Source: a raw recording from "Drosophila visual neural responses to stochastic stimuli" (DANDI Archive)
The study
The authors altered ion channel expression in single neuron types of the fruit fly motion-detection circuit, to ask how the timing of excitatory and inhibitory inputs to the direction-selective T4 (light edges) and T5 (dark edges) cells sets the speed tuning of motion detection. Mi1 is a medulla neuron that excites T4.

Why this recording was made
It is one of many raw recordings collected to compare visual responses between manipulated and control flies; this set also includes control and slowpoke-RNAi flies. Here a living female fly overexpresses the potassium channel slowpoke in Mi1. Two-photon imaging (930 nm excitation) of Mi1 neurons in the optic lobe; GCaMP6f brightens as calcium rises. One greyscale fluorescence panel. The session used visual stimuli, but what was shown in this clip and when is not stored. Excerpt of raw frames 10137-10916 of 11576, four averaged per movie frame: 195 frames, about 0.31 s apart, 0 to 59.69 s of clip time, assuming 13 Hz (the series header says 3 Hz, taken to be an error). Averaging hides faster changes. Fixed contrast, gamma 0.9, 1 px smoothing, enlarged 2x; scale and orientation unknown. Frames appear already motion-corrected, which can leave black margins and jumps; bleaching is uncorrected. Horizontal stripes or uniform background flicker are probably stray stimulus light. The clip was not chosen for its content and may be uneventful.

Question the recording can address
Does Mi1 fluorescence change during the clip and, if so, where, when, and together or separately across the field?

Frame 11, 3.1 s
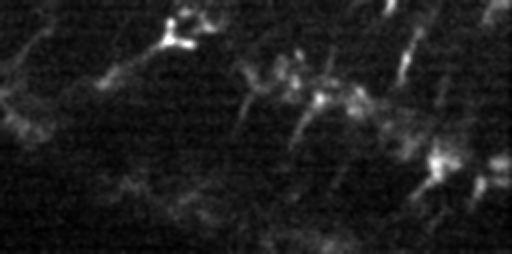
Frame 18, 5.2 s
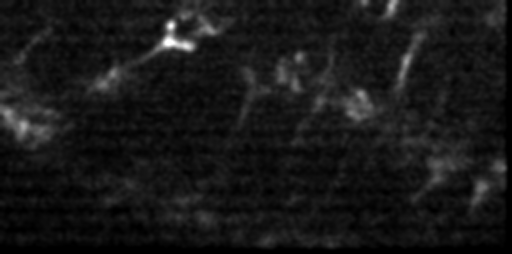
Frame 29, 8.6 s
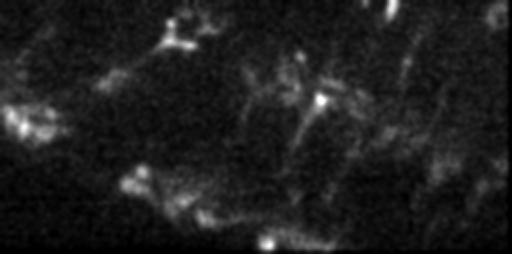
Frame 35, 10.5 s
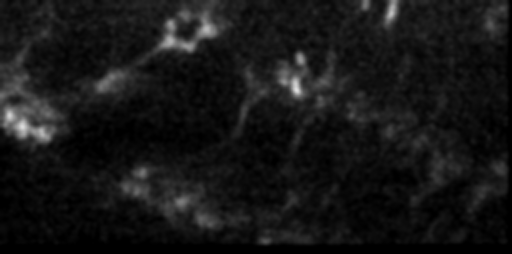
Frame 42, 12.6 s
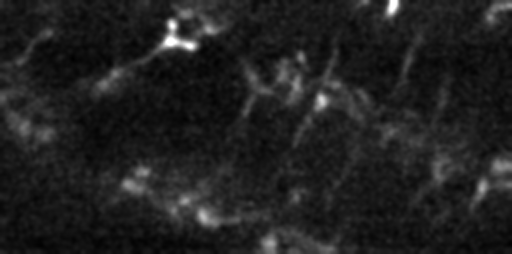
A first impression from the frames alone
Opposite ends of the field are active in alternate steady periods, so the quiet periods are probably of two kinds. Seen: in the steady-background periods near 13-17 and 33-38 s the outermost cluster is strong (13.2-15.1, 33.8-35.7 s) and the arbor nearest the fork is dim. In those near 4-7, 24-27 and 43-47 s the fork-end arbor gains signal (5.2-6.8, 26.2-27.4, 44.3-47 s) and the outermost cluster is only modest. Lower terminals are faint in most of both kinds. Inference: the steady periods are not one repeated blank; two alternating patterns with equal mean light could give a bright patch, or the end of one, to different columns. This would explain the 19-20 s recurrence in the notes without giving the cells a slow rhythm of their own, and it weakens the idea that steady background means no light increments. Caution: the fork-end arbor is brightest when the field is displaced.

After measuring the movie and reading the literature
Two kinds of quiet period not supported
In one fly's visual system a few nerve-cell branches (6 of 25 measured sites) brightened on their own while the screen was apparently plain grey, but five grey periods give no significant sign of two alternating grey stimuli, and part of the apparent alternation follows tissue movement.

The decisive tests, a stimulus log, receptive-field maps and the full 11,576 frames, could not be run, and the source paper could not be opened. Five steady periods can weaken the claim but not disprove it.

Mi1 cells relay brightening to the motion circuit, so they should fire in flicker and rest under a plain screen. The clip alternates 5 s of flicker with 5 s of steady background, and the lower terminals are faint in 5 of 5 steady periods. Are the steady periods of two kinds, with the outermost cluster bright in some and the fork-end arbor in others?

The outer events are real: peaks at 14.2 and 33.8 s, in frames at the reference position with the fork undimmed, in 2 of 2 even periods. They still alternate after displacement is regressed out. But the parity contrast has p=0.06, and in reference-position frames periods 1 and 4 are equal (551, 555).

The fork-end half is weaker (p=0.54). Without the last second of each period its means are 383, 289, 341, 311 and 401, because the big rises lead into flicker responses. In flicker its brightness climbs from 448 to 1070 with displacement while the fork dims, so focus has changed. Displacement recurs at 18.5 s, near the 19-20 s recurrence that the first reader wished to explain. One rise, at 26.2 s, is at reference position and stands.

Stray light tests the stimulus. Fine stripes of 18.8 pixels mark steady frames in 6 of 6 movies and fall 2.4- to about 40-fold in flicker; they probably come from the projector's rendering of grey. In this clip neither stripe power (p=0.50) nor mean background (p=0.60) alternates. This argues against extended patterns in one class of period, not against a small patch. Pattern parity across sites reaches only its floor, p=0.10, and 0 of 5 other movies show it significantly.

The steady periods are therefore most likely the same grey, with local transients in different columns. This last is seen at 6 of 25 sites here and 5 of 109 elsewhere, without a consistent genotype pattern. Several begin soon after flicker, some in displaced frames. Their cause is untested: after-responses, spontaneous activity, or eye movements. The nearest paper opened shows that retinal saccades activate fly visual neurons under stationary scenes (PMC10103069), but no eye record exists here.

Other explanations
1. Two alternating steady stimuli with equal mean light (first reader): about 10%. For: 2 of 2 even periods have outer peaks; residuals alternate. Against: stripes and mean light do not alternate; P1 equals P4 in reference frames; fork-end p=0.54; 0 of 5 other movies. A small patch is not excluded.
2. Displacement or defocus makes the whole alternation: about 8%. For: fork-end scales with margin while fork dims; displacement recurs at 18.5 s. Against: outer peaks and the 26.2 s rise are at margin 0.
3. Slow 19-20 s cellular rhythm: about 3%. Against: 20 s is twice the stimulus cycle, and all six movies have autocorrelation 0.31-0.36 at 20 s. For: the main clip has only 0.13 at 9.85 s, against 0.21-0.41 elsewhere.
The remainder is undecided. The following concern only the cause of the transients and are compatible with the best explanation:
a. Retinal movements sweep screen edges across some receptive fields (about 20%). Spontaneous retinal saccades activate fly visual neurons under stationary scenes (PMC10103069); no eye record here.
b. After-response to the last flicker frames (about 20%). Both outer peaks are 1.0-1.4 s after flicker ends; four of six detected sites are in P1, three of them beginning by 4.3 s, soon after flicker. Against: fork-end at 26.2 s is 3.4 s after it.

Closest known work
Nearest opened: PMC10103069 (passages): spontaneous retinal saccades under a stationary scene shift receptive fields and activate visual neurons. Same: activity with no screen change. Differs: electrophysiology of LC14 and lobula plate cells with eye tracking; not Mi1 calcium. What would be left as new is only local Mi1 transients under apparent grey, cause unknown.
PMC8371135 (passages): calcium imaging of Tm9 and T5 with 3 s grey before ternary noise. Differs: OFF pathway; passages read report no local events in grey.
PMC7485980 (passages): serotonin raises L1/L2 calcium under constant luminance. Differs: drug-evoked, lamina neurons.
PMC6079023 (opening in search result only): Mi1 calcium falls on optogenetic hyperpolarisation of L1; no grey-screen result seen.

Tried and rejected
Frozen flicker: background does not repeat strongly (main r=0.11 at 9.85 s, 0.17 at 19.08 s, -0.27 at 19.7 s).
Background drift or level: no alternation.
Saturation: at most 0.22% of pixels in a frame.
Projection, averaging, excerpting: four-frame averaging hides fast events but cannot create 1-2 s events; it blurs stripes, and the contrast floor clips dark pixels (up to 21% in a frame). The 60 s excerpt leaves only five steady periods, which could itself produce an apparent alternation. Motion correction cannot remove focus changes.
Travelling wave across the upper band in P1: seen in 1 of 5 steady periods, dropped.
Genotype effect on transients: sites 6/25, 0/27, 2/18 (slowpoke); 1/21 (control); 1/19, 1/24 (RNAi); no consistent pattern.
Odd/even structure of flicker blocks: main p=0.10, others 0.10-0.80. Fork-end means per flicker block do alternate (932/429/672/498/730), as does displacement (4.5/0.7/3.8/2.3/4.9 px).
Controls: the stripe test separates flicker from grey in every movie. The event detector finds the visible 4.3, 14.2 and 26.2 s events but misses 33.8 s; with a looser window counts rise to 9 of 25 and 14 of 109. The reference-position column of a check disagrees with the margins in a check and is not used.

